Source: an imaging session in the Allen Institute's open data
# Ten minutes at one synapse: glutamate arrives in local, second-long bouts in mouse visual cortex

Just below the surface of a mouse's primary visual cortex, a knob of membrane about a micrometre wide spent most of ten minutes receiving scattered pulses of glutamate. On 36 occasions it received a barrage. The barrages lasted about a second, and a labelled branch 6 µm away did not follow them. The greatest run of them began less than a second after the brain, which was otherwise almost always moving, shifted to one side and fell still for the only long spell of the recording.

That knob was the one clear glutamate source in the session. This is therefore a portrait of a single probable synapse, with a fainter second site for comparison. It shows how unevenly one excitatory connection can spread its traffic over time when the animal has no task.

## The system and the experiment

A cortical neuron collects excitation at thousands of synapses. At each one, an arriving spike may release a vesicle of glutamate, which acts briefly before it diffuses away and is taken up. The glutamate at one synapse thus reflects both the firing of one sending neuron and the reliability of its terminal. The voltage of the receiving cell blends all of these inputs and hides who contributed what.

This session tested two fluorescent sensors meant to show both sides of the exchange. The green one, iGluSnFR4f, brightens when it binds glutamate. In published work it rises in under 2 ms after a spike and fades with a time constant of about 26 ms (Aggarwal and colleagues, Nature Methods, 2025). The red one, VADER, reports membrane voltage. Its published version brightens during spikes but is largely blind to synaptic potentials (Yang and colleagues, bioRxiv preprint, 2026).

The mouse was a five-month-old wild-type male, head-fixed over a running disc. A SLAP2 two-photon microscope, which scans only chosen patches of tissue, watched two depths at once for 619 seconds. The depths were 87 and 134 µm, around the border of layer 1 and upper layer 2/3. The patches covered five short stretches of dendrite and a cell body at each depth. The cell bodies served as landmarks for tracking movement, and the deeper one was out of focus. The cell type is not recorded, and the pieces cannot be traced to a common neuron.

No stimulus, running speed or pupil size was recorded. The only witness to behaviour is the brain itself, which shifted sideways over a range of 3 to 4.5 µm. The two depths moved in step, with no measurable delay and a correlation of 0.93 between their speeds. Such movement usually comes from the animal's body, but it cannot distinguish walking from grooming or fidgeting.

Brightness is given below as a multiple of rest, the level that a spot's smoothed signal stayed under for the dimmest fifth of the time. It is not a glutamate concentration.

## One synapse works in bouts

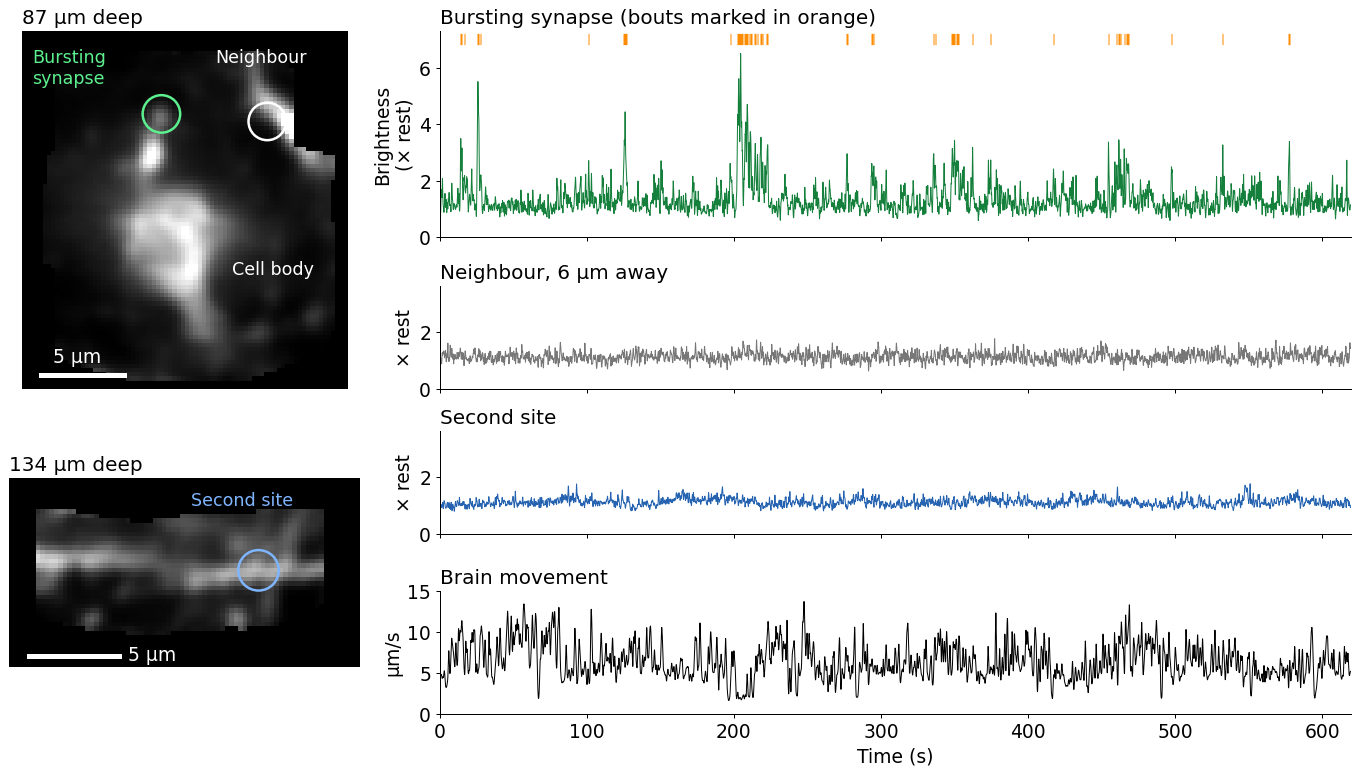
The active knob lay at the end of a short labelled process, about 8 µm from the centre of the shallower cell body. Its shape suggests a dendritic spine, although an axon terminal carrying the sensor would look similar. It is called the bursting synapse here. A spot of similar resting brightness on the edge of another branch, the neighbour, shows what noise alone looks like.

The synapse went through 36 bouts, meaning spells in which its smoothed brightness stayed above twice rest for at least half a second. That is 3.5 bouts a minute. The median bout lasted 0.86 s and the longest 4.0 s. Brightness averaged 3.0 times rest during bouts and reached 6.5 times rest in the strongest. Bouts filled 6.7% of the recording but held 37% of all the signal above rest. The exact count depends on where the line is drawn: 57 bouts at 1.75 times rest, and 15 at 2.5 times.

Chance pile-ups of independent pulses do not explain this. With the same signal cut into 50 ms pieces and reordered at random, typically 2 bouts appeared, and never more than 7 in 200 tries. The neighbour had none, although much dimmer and noisier background spots did cross the same line, one of them as often as the synapse.

The activity often stuttered. Of the 35 gaps between bouts, 13 lasted under a second and look like dips within one longer spell. Joined across those dips, the bouts form 23 episodes of up to 10 s, separated by as much as 73 s. The timing of these episodes could not be told from random (p = 0.09, or 0.7 without the largest surge). Over the whole session the synapse was steady, with 19 bouts in the first half and 17 in the second. It showed no sign of running down under the laser.

The probable cause is a sending neuron that alternates between sparse firing and short spells of rapid firing. Its terminal could sharpen the contrast if each spike made release by the next more likely, a common property known as facilitation. The sending cell's spikes were not seen, so the two contributions cannot be separated.

## Slow bouts are built from fast pulses

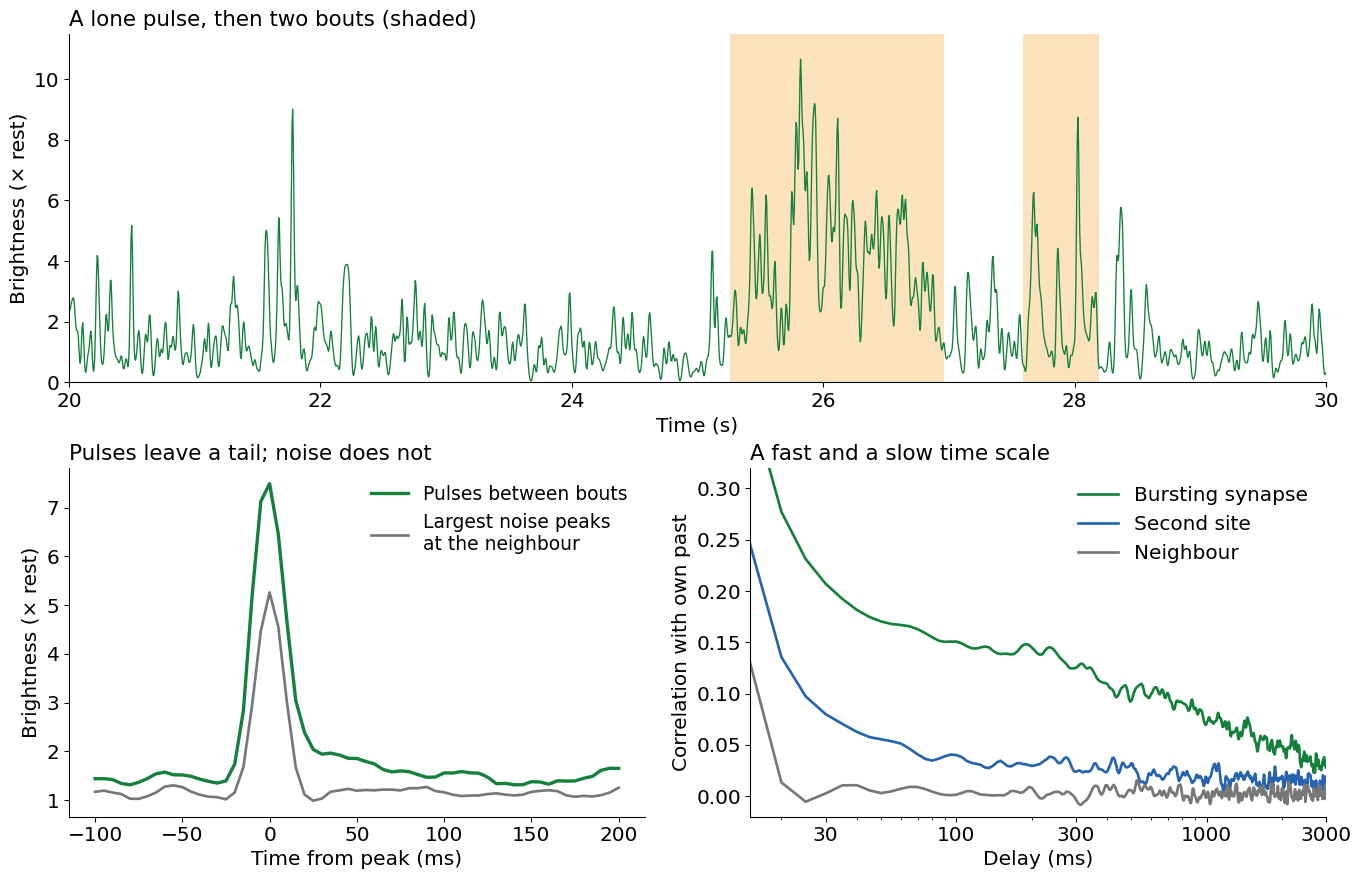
Seen close up, a bout is ragged, and the synapse also produces brief pulses between bouts. It reached five times rest, averaged over 25 ms, on 347 occasions, about once every three seconds between bouts and four times a second within them. The neighbour did so 10 times. Not every peak is a release, because a brighter spot is also noisier. The random arrival of photons on top of the synapse's slow swings would alone give 110 to 155 such peaks, including about half of those within bouts. Even so, the fast flicker within bouts had at least twice the variance that this noise would produce. The peaks are not a count of vesicles, because small releases are lost and close ones merge.

On average the pulses are slightly lopsided, with the lingering tail expected of transmitter release. Noise peaks at the neighbour are symmetrical. The way the synapse's signal resembles its own recent past reveals two time scales. One part fades with a time constant of roughly 20 ms (16 to 33 ms, depending on how noise is allowed for). The other fades over about a second (95% interval 0.7 to 1.6 s), some fifty times as long.

The fast value is near the published speed of the sensor, and at the limit of what this recording resolves. It probably says more about how quickly the sensor lets go of glutamate than about how long glutamate stays in the cleft. The slow value is far too long for the sensor to explain. To keep so fast a sensor bright for a second, glutamate most likely has to be supplied again and again. During the strongest barrages, then, the terminal was probably releasing at intervals of tens of milliseconds, and it could keep going for several seconds.

## The bouts stay local

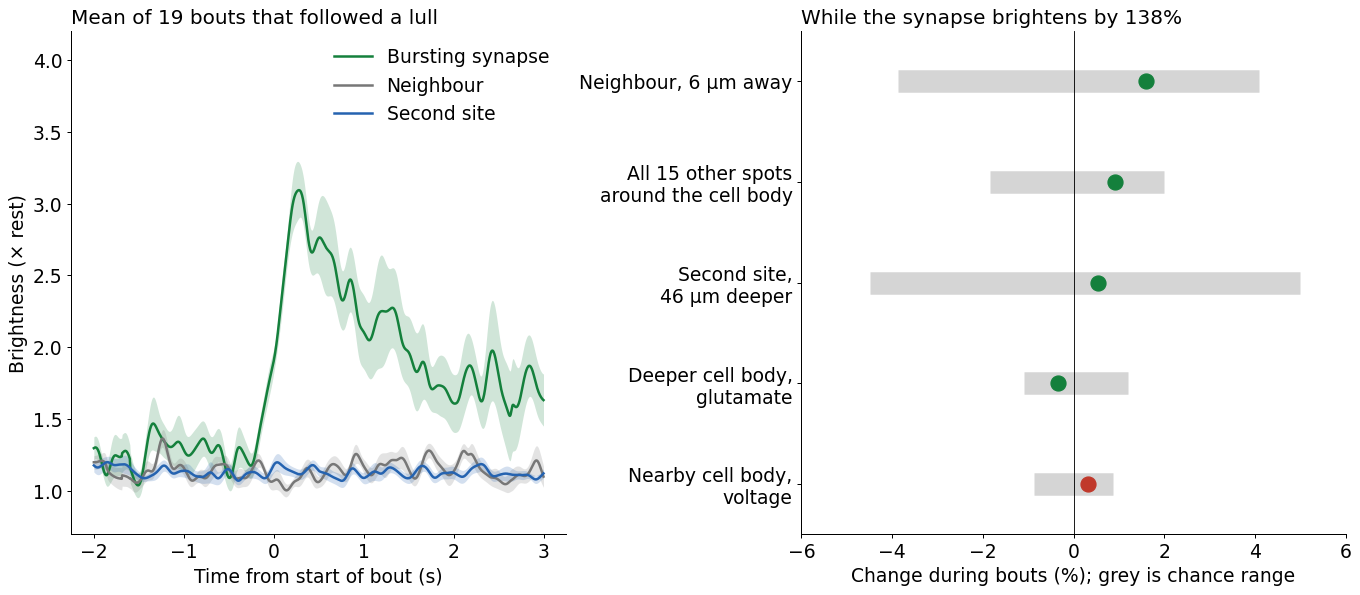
A bout might have been one synapse's share of a wave of glutamate passing through the cortex. The other spots in view show no such wave. While the synapse was 138% brighter than between bouts, the neighbour changed by 1.6%, within a chance range of about 4% either way. All 15 other measured spots around the cell body together changed by 0.9%. The second site, 46 µm deeper, changed by 0.5%, and the green signal of the deeper cell body by −0.3%. None of these exceeded chance. The whole patch containing the synapse did brighten, by nearly 2%, but about half of that was the measured spot itself and the remainder may be its blurred fringe.

This fits the known anatomy. Cortex packs roughly one glutamate synapse into each cubic micrometre, and diffusion and uptake keep most of each release close to its source. Here the bouts produced no detectable rise 6 µm away. The simplest reading is that this glutamate came from one axon. But most of the comparison spots were dim background, and none at this depth showed release of its own. The result argues against a general flood of glutamate and leaves open whether other synapses were active at the same moments.

The two depths did share a weak flicker in their overall green brightness (correlation 0.24 after allowing for tracked movement). But the red signal at the shallow depth followed the deep green signal almost as well (0.19). A fluctuation that crosses colours is more likely to come from leftover movement or changes in illumination than from shared glutamate input.

## The greatest surge came as the brain shifted and fell still

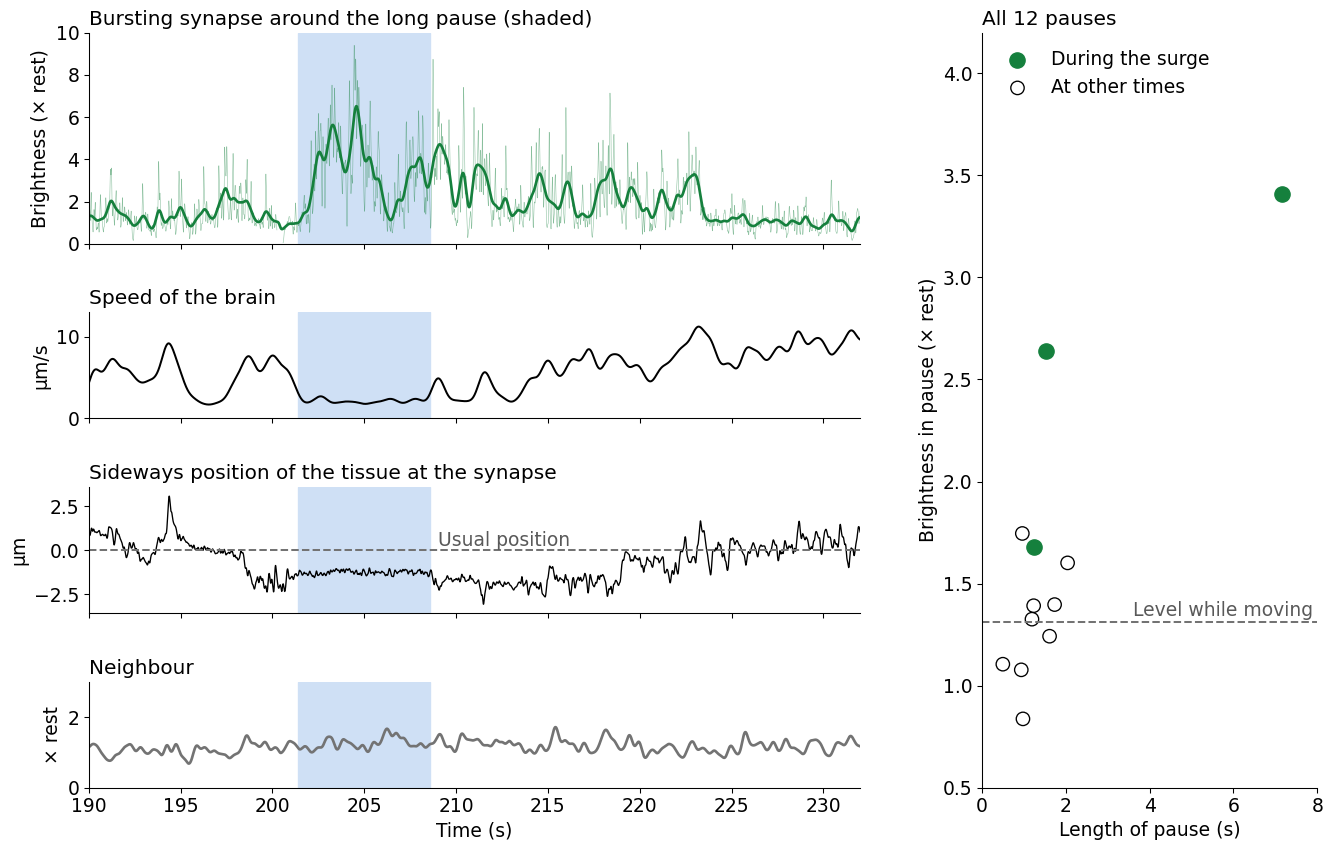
The brain was rarely quiet. Tracked at the deeper level, its median speed was about 6 µm per second, and it dropped below half that in only 12 pauses, which made up 3.4% of the session. Eleven of them lasted about two seconds or less. One, a little over three minutes in, lasted 7.2 s.

About 0.7 s after that pause began, the synapse switched on abruptly. It produced its longest and brightest bout, then eight more, in a surge lasting 21 s. Its best seven seconds here averaged 3.7 times rest, whereas its best seven seconds anywhere else averaged 2.3. This one surge held 17% of the session's signal above rest.

Stillness was not the only unusual thing about this stretch. Three seconds before the pause, the tissue slid about 1.6 µm from its usual position, and it stayed there for 21 s, through most of the surge. No other such displacement lasted more than 5 s. The mouse may have changed its posture. The shift may also explain why the neighbour was 8% brighter across the surge without following the individual bouts.

A structure this small can brighten simply by drifting into focus, a known hazard when imaging synapses in moving mice (Ryan and colleagues, Journal of Physiology, 2020). But the displacement is unlikely to have created the bouts. During the pause the tissue held its sideways position to within about 0.4 µm, and its tracked depth was unusually steady. Meanwhile the synapse swung from 6.5 times rest down to 1.1 and back up. In the nine seconds elsewhere when the tissue came within half a micrometre of the same position and depth, the synapse averaged only 1.1 times rest. Across the session, position and movement predicted none of its signal in stretches held back for testing, although they predicted 20 to 27% of the variation in green brightness of the two cell-body patches.

It is tempting to conclude that the sending neuron prefers a still animal. Behavioural state is known to reach the visual pathway early: most relay cells of the visual thalamus fire more as arousal rises (Molnár and colleagues, Cerebral Cortex Communications, 2021). This axon's origin is unknown, but one that surged at rest would be running the other way. One guess is that its cell is held down by inhibition during activity and escapes when the animal settles. A change of posture, or a shift of gaze that brought something into that cell's receptive field, would serve equally well. The coincidence happened once, and the rest of the session does not confirm it.

## Moment to moment, the synapse does not follow brain movement

In the nine pauses outside the surge, the synapse averaged 1.34 times rest, against 1.31 while the brain was moving. Outside the surge its correlation with brain speed was 0.02. Even the surge outlasted the stillness: once movement had returned to its usual level, the synapse averaged 2.1 times rest for about eight more seconds before falling quiet. Most bouts, including the second brightest, occurred while the brain was moving.

Nor did the synapse announce movement. In the second before 73 sharp increases in movement it averaged 1.35 times rest, inside the chance range of 1.24 to 1.39, and it did not change as the movement arrived. There was a hint in the other direction. In the second before the 19 bouts that followed a lull, the brain moved more slowly than usual, at 5.3 against 6.4 µm per second (p = 0.01). But the difference was no longer reliable without the two bouts beside the long pause (p = 0.2).

So this axon does not carry a running copy of the movements that shake the brain. If behaviour governs it, the governing variable may be slower, such as arousal that takes seconds to fall and recover, or something that went unrecorded. Short pauses may simply have been too brief to change the animal's state.

## A second site pulses without barrages

A spot on a thin dendrite at 134 µm also behaved like a synapse, though less convincingly. Its signal had a fast part that faded in about 24 ms (95% interval 16 to 32 ms), close to the sensor's published 26 ms and absent from the red light at the same place. Its individual pulses were mostly too small to tell from noise.

It never produced a bout. Its slow fluctuations carried about a fifth as much variance as its fast ones, compared with over two fifths at the bursting synapse. The two sites were unrelated both in their second-by-second swings (correlation 0.01) and in their fast pulses (0.00). They probably listen to different neurons, perhaps with different firing habits, although a weaker or less well focused synapse would also be less likely to reach the threshold for a bout.

This site was about 5% dimmer in the most agitated quarter of the session than in the calmest. That is probably optical rather than a sign of an input that favours quiet. Two other spots in the same patch dimmed even more, by 7 to 10%, while a spot on another dendrite changed in the opposite direction.

Of the 21 candidate spots in all, these two were the only ones with a convincing fast glutamate signature. Three others fluctuated weakly, and 16 could not be told from noise by their time course. These are not silent synapses. Many lay on dim background or at the edge of a patch, and the dendrites in view must have received many inputs too faint to detect.

## What the receiving cell did remains open

The nearby cell body may or may not belong to the same neuron as the synapse. The red voltage signal of the whole patch around it changed by 0.3% during bouts, within a chance range of 0.9% either way. Leaving out the great surge gave a rise of 1.2%, but that did not hold in a less noisy version of the same signal. At the synapse itself, red light rose by only 7% as much as green in absolute terms. Leakage of green light into the red detector could account for that, so it cannot be read as a local depolarisation.

Neither cell body yielded spikes that could be trusted. Each showed some fifty brief red flashes, but those in one cell came with green flashes, as an optical disturbance would, and those in the other bore the marks of a processing artefact. VADER's published spikes last little more than a millisecond in the living brain, while the signals available here were sampled every 5 ms. The microscope also made faster voltage recordings from cell bodies, but those were not available. The cells may well have been firing unseen.

A small effect is what other work would predict in any case, since one cortical synapse usually moves the cell body by around a millivolt or less. The consequences of a bout are more likely to be local. Repeated release for a second should let slow NMDA receptor currents add up and admit calcium to a spine, which is one of the conditions for changing a synapse's strength. That last step is a guess. What this one mouse shows is that a single site can receive such barrages several times a minute, without a task, while a branch 6 µm away shows no sign of them.

